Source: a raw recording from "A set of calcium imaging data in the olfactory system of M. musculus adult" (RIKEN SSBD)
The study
In vivo two-photon GCaMP imaging of the adult mouse olfactory system, from sensory neurons to mitral/tufted cells, comparing activity during nasal airflow (natural breathing, artificial sniffing or continuous flow) and during odors at several dilutions.

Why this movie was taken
It is one of a concentration series, here valeraldehyde 1:100000 with periodic airflow, one artificial sniff per 0.6 s; a companion recording uses continuous airflow. Odor and airflow are inferred from file labels (airflow also from the series' signals). The signal is inferred to come from mitral/tufted cell dendrites in glomeruli; GCaMP variant not recorded. Both panels show the same 509 x 24 µm strip (0.66 µm per pixel, enlarged 3x). Top: gray fluorescence, lightly smoothed. Bottom: blurred dF/F against the mean of 41-46 s: black no change, red +30%, yellow +80%, white +150% or more, blue -25%, cyan -50%. 188 frames, 0.106 s apart, each the mean of 3 scans, cover 41.0-60.8 s of a 315 s recording. Stimulus times are not recorded; the first of six odor presentations is inferred to start at about 48 s. No motion or bleaching correction; not chosen for its content, so it may be uneventful.

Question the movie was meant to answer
Does fluorescence in this strip change with the airflow pulses or around the inferred odor time, and if so where and when?

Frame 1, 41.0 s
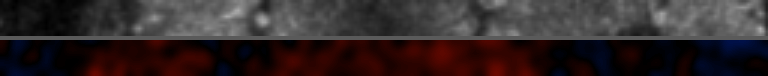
Mitral and tufted cells, the output neurons of the olfactory bulb, are probably being filmed where their apical dendrites branch into tufts inside glomeruli. There, axons of sensory neurons sharing one odorant receptor release glutamate onto the dendrites, depolarization lets calcium in, and GCaMP brightens, while local interneurons limit and time the response. At 509 µm, the strip is long enough to span several mouse glomeruli, which are typically 50-100 µm across. Fine-textured fluorescence fits packed dendrites; the dark gaps may be vessels or unlabelled cells, and a bright spot roughly 10 µm wide could be a cell body.

In other work, airflow alone can drive this pathway, partly because some sensory neurons respond to mechanical pressure. The experiment asks whether artificial sniffs every 0.6 s pace these dendrites, and how very dilute valeraldehyde alters that pacing from about 48 s.

Now, before the inferred odor, the dendrites show only modest, patchy calcium differences: the middle of the strip and a patch nearer its dim end sit slightly above the 41-46 s mean, while the far, brighter end lies slightly below it. The elevated stretch could be caught near a sniff-driven peak, but noise or slow drift could look the same, and one frame cannot show rhythm.

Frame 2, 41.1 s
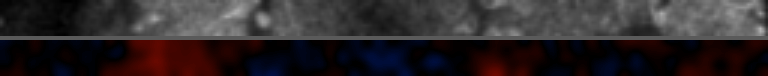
The dendrites start no new calcium event over this tenth of a second, but calcium appears to drain from some of them. The middle stretch falls from slightly above the 41-46 s mean to at or slightly below it, about 7 percentage points. The patch nearer the dim end stays elevated, as does a small spot just beyond the middle, while the bright end rises from slightly below the mean to about or just above it.

This makes slow drift, raised earlier for the middle stretch, an unlikely explanation. Glomeruli on different phases of the sniff cycle could produce such opposite changes, since each gets input from a different receptor type. The middle's fall is several times the scatter expected over so large an area, so noise is a poor account of it, and such a partial loss in 0.1 s is possible for a fast GCaMP. The bright end's small rise is within its scatter, and slight uncorrected tissue movement could contribute. The patch that stays elevated is also a candidate for real calcium, but only a return every 0.6 s would tie it to airflow.

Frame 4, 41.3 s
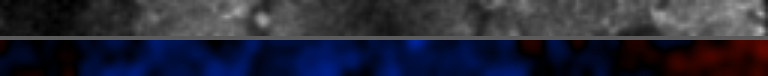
The dendrites now dim in sequence, as if calcium from an earlier input is being cleared at different times in neighbouring glomeruli. The middle stretch falls first, below the 41-46 s mean by 41.2 s, and stops sharply at the dark gap beside the possible cell body. The patch nearer the dim end returns to about the mean at that moment and drops below it only by 41.3 s. The bright end goes the other way, rising modestly and staying above the mean.

Coherent changes over tens of micrometres that respect an anatomical border make pixel noise less likely than I suggested, although a small shift in focus could still contribute. The patch I favoured as persistent has not lasted; its fall over about 0.2 s is plausible for a fast GCaMP. Because the reference mean includes any sniff-driven peaks, a value below it may simply be a trough between sniffs, without active inhibition. Recovery near 41.6-41.8 s would support pacing.

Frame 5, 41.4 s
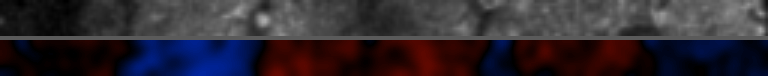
The tufts in the middle stretch appear to receive a new input. Across about 150 µm, from the possible cell body to the next dark gap, they go from below the 41-46 s mean to modestly above it within a tenth of a second. The roughly 85 µm domain beyond that gap rises too. A fast rise fits calcium entering depolarized dendrites, perhaps as the next sniff arrives, though it comes before the 41.6-41.8 s I proposed and may not have peaked.

The patch nearer the dim end sinks further, so it still lags the middle, as glomeruli with different sniff phases would. The bright end drops from slightly above the mean to slightly below it, but this domain fluctuates more than the middle, so one small fall cannot separate calcium loss from noise or a focus shift. Yet the changes break at tissue borders and span glomerulus-sized domains, which favours separate glomerular inputs over random noise. One more cycle is needed to show pacing.

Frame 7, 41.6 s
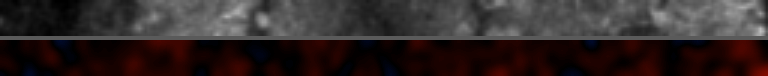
The tufts in the neighbouring domains move through what looks like one staggered sniff cycle. The middle stretch and the domain beyond its dark gap stay raised at 41.5 s, with the middle most evenly elevated then, and by 41.6 s both sink to barely above the 41-46 s mean, as calcium clears after a brief input. The roughly 90 µm patch toward the dim end, on the other side of the possible cell body, recovers as they fall: its deficit shrinks at 41.5 s and is gone by 41.6 s. The bright end also climbs back to slightly above the mean.

The middle was also falling at about 41.0-41.1 s with the patch lagging, so this order repeats roughly 0.6 s later and strengthens the case for sniff pacing. Different receptor inputs or local inhibition could set the lag. The near-uniform strip now is probably a crossing of phases rather than shared activation. Changes are small, and one repeat cannot exclude rhythmic tissue movement.

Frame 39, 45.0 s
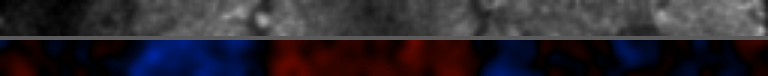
The tufts are still paced at close to the sniff interval, several cycles after 41.6 s and before the inferred odor. In the latest cycle the middle stretch begins rising at about 44.4 s, is high at 44.5-44.6 s, dips below the mean by 44.8-44.9 s and is high again at 45.0 s. The patch on the other side of the possible cell body again lags: it peaks at about 44.7 s, as the middle empties, and is low again now. A recurring lag of about 0.2 s with a sharp border between neighbours fits glomeruli receiving the same airflow through different receptor inputs, perhaps shaped by local inhibition.

The domain beyond the dark gap pulses with the middle, but only about a third as strongly. At 45.0 s it has not visibly risen, which in so small a signal may be scatter. Landmarks stay put and resting brightness is unchanged, so lateral movement is unlikely. A focus shift shared by the whole strip would make domains brighten together or oppositely; it cannot easily hold two neighbours a third of a cycle apart.

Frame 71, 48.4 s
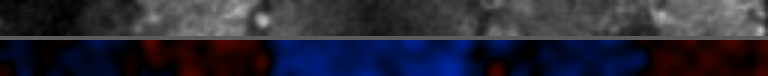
The tufts remain locked to the sniff at about the inferred odor onset, with no added response. In the latest cycle, the middle stretch is low at 47.8-47.9 s, modestly raised at 48.0-48.2 s and low again by 48.3 s. The patch across the possible cell body is high at 47.7-47.8 s, lowest at 48.0-48.1 s and high again at 48.3 s. Both still swing about 10% either side of their mean, as before.

The patch looks almost opposite to the middle in single frames, but across cycles it still peaks about 0.2 s later, one third of a sniff. Different receptor inputs could set this delay: in other work, glutamate input to mitral and tufted dendrites itself varies in latency between glomeruli [PMC8059884]. Mitral and tufted cells also lock differently to odor-free sniffs [PMC7378796], so their mixture or local inhibition could contribute. The bright end peaks roughly half a cycle from the middle, while the domain beyond the dark gap keeps rising weakly with it.

Valeraldehyde may not have arrived, may be too dilute, or may not suit these receptors. Focus shifts could still add to the bright end's opposite swing, but fit the patch's delay poorly.

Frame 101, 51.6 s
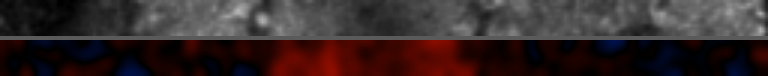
Two neighbouring glomerular domains give a strong calcium response in this interval, probably to valeraldehyde. Both begin at 49.05 s. The patch across the possible cell body jumps to at least +140% by 49.3 s and drains to baseline by 49.8 s. The middle stretch reaches about +80% at 49.15 s, empties by 49.6 s and then fires a second pulse of about +100% at 49.8-49.9 s, which the patch does not share. Their usual 0.2 s lag shrinks to 0.1 s or less at onset, as strong drive overcomes what normally delays the patch. The domain beyond the dark gap brightens only to about +10-15%; the bright end shows no clear gain.

The patch then dips to about -17% at 50.4 s, below its ordinary troughs. Smaller pulses follow on the old sniff schedule: the middle at 50.5 and 51.1 s (over +20%), the patch at 50.7 and 51.3 s (+33%), again lagging. By 51.6 s only the middle is modestly raised.

The companion recording with continuous airflow shows the same two domains, two middle pulses, a dip and a late rise at similar times. Sniff pulses therefore are not needed for this response; odor arrival, perhaps itself pulsed, probably times the large transients. A valve artefact is not excluded. Receptor adaptation, reduced transmitter release or inhibition could cause the dip.

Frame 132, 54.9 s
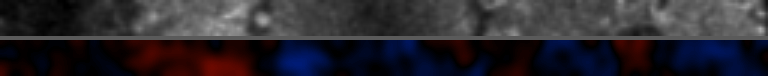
The two responsive glomerular domains lose the last of the odor-related calcium early in this interval and return to modest, sniff-paced swings. The middle stretch still peaks at about +14% at 51.7 s, but from about 52.0-52.2 s it swings about 10% either side of its mean, as before the odor. The patch across the possible cell body has its first full trough again at 52.2 s and, apart from a slightly high pulse at 52.5 s, is also back to its former range. In the latest cycle the middle is below the mean at 54.3-54.4 s, peaks at about +7% at 54.7 s and is partly below again by 54.9 s. The patch is high at 54.2-54.3 s, lowest at 54.7 s and high again at 54.9 s, still about 0.2 s behind the middle.

A gain that appears and then disappears while the 0.6 s rhythm persists supports a transient valeraldehyde effect on top of airflow drive. The odor has probably ended, though receptor adaptation or presynaptic inhibition of sensory axons could also reduce it. The patch's dip below the mean need not be post-odor inhibition, since it also had troughs before the odor. The bright end is near its lowest sniff phase when the middle peaks at 54.7 s, as before the odor, with little change in its average.

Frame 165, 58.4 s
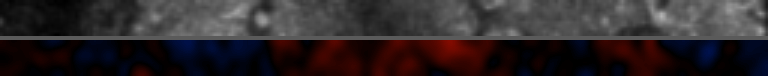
The tufts remain paced by airflow about 9 s after the strong response, with no renewed odor response. The middle stretch still makes a modest calcium pulse per sniff: raised at 57.6-57.7 s, below the mean by 57.9-58.0 s, and back at about +11% by 58.3 s. Its swing and average match those before the odor, so the airflow drive appears intact.

The patch across the possible cell body also keeps its pulse and its lag of about 0.2 s. It rises slightly and unevenly at 57.8-57.9 s, falls to about -12% at 58.2-58.3 s and is recovering now. That swing is only slightly smaller than before the odor; mainly, its average has slipped by 2-3 percentage points since 52-55 s. Lingering inhibition or adapted sensory input could lower it, but so could a slow focus change or bleaching, and the bright end slips by a smaller amount too. Uniform bleaching alone would not spare the middle.

The bright end is low at 57.7 s, about or slightly above the mean at 57.9-58.0 s and low again by 58.2-58.3 s, so it keeps its own phase roughly half a cycle from the middle.

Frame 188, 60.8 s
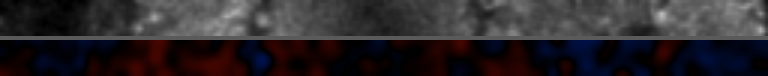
The tufts end the movie still driven by each sniff, with no second odor response. In the last cycle the middle stretch is lowest at 60.4 s, crosses above the mean by 60.6 s, peaks at 60.7 s at about +8%, and is already near the mean at 60.8 s.

The patch across the possible cell body follows about 0.2 s later: it is raised at 60.3 s, lowest at 60.6 s and modestly raised again at 60.8 s. Its pulses remain close to their pre-odor size on a slightly lower average, so any lingering inhibition or adaptation is weak, and slow drift could explain the lower level. The bright end is slightly high at 60.4-60.5 s and low by 60.7 s, nearly opposite to the middle.

Overall, airflow probably sets the rhythm and each domain keeps its own timing, while dilute valeraldehyde probably drove the large, brief response of two domains at about 49-50 s and enlarged their sniff pulses until about 51.5 s. Rhythmic focus shifts could contribute to the small swings, but explain neither the patch's delay nor that selective response well. One odor presentation cannot show that it repeats.

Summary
Sensory axons sharing one receptor excite mitral and tufted cell dendrites in each glomerulus. Calcium entry brightens GCaMP, and local interneurons limit the response. The signal's dendritic origin is inferred. From 41.0 s to the end, neighbouring glomerulus-sized domains pulse every 0.60 s. The middle stretch and the patch beside the possible cell body swing about 10% either side of their means; the domain beyond the dark gap and the bright end swing about 3-5%. The patch peaks 0.2 s after the middle, and the bright end about half a cycle away. The middle, about 140 µm, is wide for one glomerulus (median effective diameter 78 µm [PMC12686850]), yet pulses as one unit.

The main event starts at 49.05 s in both the middle and the patch. The patch reaches at least +140% by about 49.3 s and is at baseline by 49.8 s. The middle gives two pulses, about +80% at 49.15 s and +100% at 49.8-49.9 s. The patch dips to about -17% at 50.4 s. Smaller enlarged pulses follow on the sniff schedule until about 51.5 s, and ordinary swings resume by about 52.2 s. The patch and bright end later drift 2-3 points lower.

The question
Yes for both parts, with causes inferred. Fluorescence follows the sniff interval throughout in separate domains. The companion recording with continuous airflow lacks this rhythm: the middle's sniff-period swing there is under 1%. This supports airflow pacing. Movement driven by the pulses would vanish too, but a shared focus shift cannot easily produce a delay of one third of a cycle.

Around the inferred odor time, the middle and patch respond strongly, about 1 s after 48 s. The domain beyond the gap shows only about +10-15%, and the bright end no clear gain. The companion shows nearly the same response in the same two domains, so sniff pulses are not required. Valeraldehyde is the likely cause; without a clean-air valve control, a pressure pulse cannot be excluded. One presentation per airflow condition cannot establish repeatability.

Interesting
1. The same odor response takes different shapes in neighbours: two equal-sized bursts in the middle, one burst then a dip in the patch. With continuous airflow the patch shows a second burst of about +47%, absent here, then a shallower dip. Receptor kinetics, adaptation, inhibition or pulsed odor could explain this. In other work, such suppression in mitral and tufted cells usually accompanies reduced glutamate input [PMC8059884]. Confidence: high for the sequence, low for its cause. Record odor concentration, image glutamate and calcium together, and block GABA receptors locally.

2. Neighbours keep a 0.2 s lag from sniff to sniff, but it shrinks to 0.1 s or less when the strong response begins, then returns near 51.3 s. In other work, mitral cells advance their firing phase when odor drive overcomes inhibition [PMC7378796]; odor arrival itself may instead set the timing here. Confidence: high for the baseline lag, moderate for its shrinkage at 0.1 s sampling. Image faster, vary odor timing against the sniff and label the two cell types.

3. After about 50.4 s the middle's remaining odor signal comes as separate sniff pulses here, but as a smooth plateau of about +17% with continuous airflow. Airflow may divide a weak odor signal into packets while a strong one follows odor arrival. Confidence: moderate, from one trial each. Compare all six presentations across dilutions, with clean-air valve controls, while imaging sensory axon terminals.

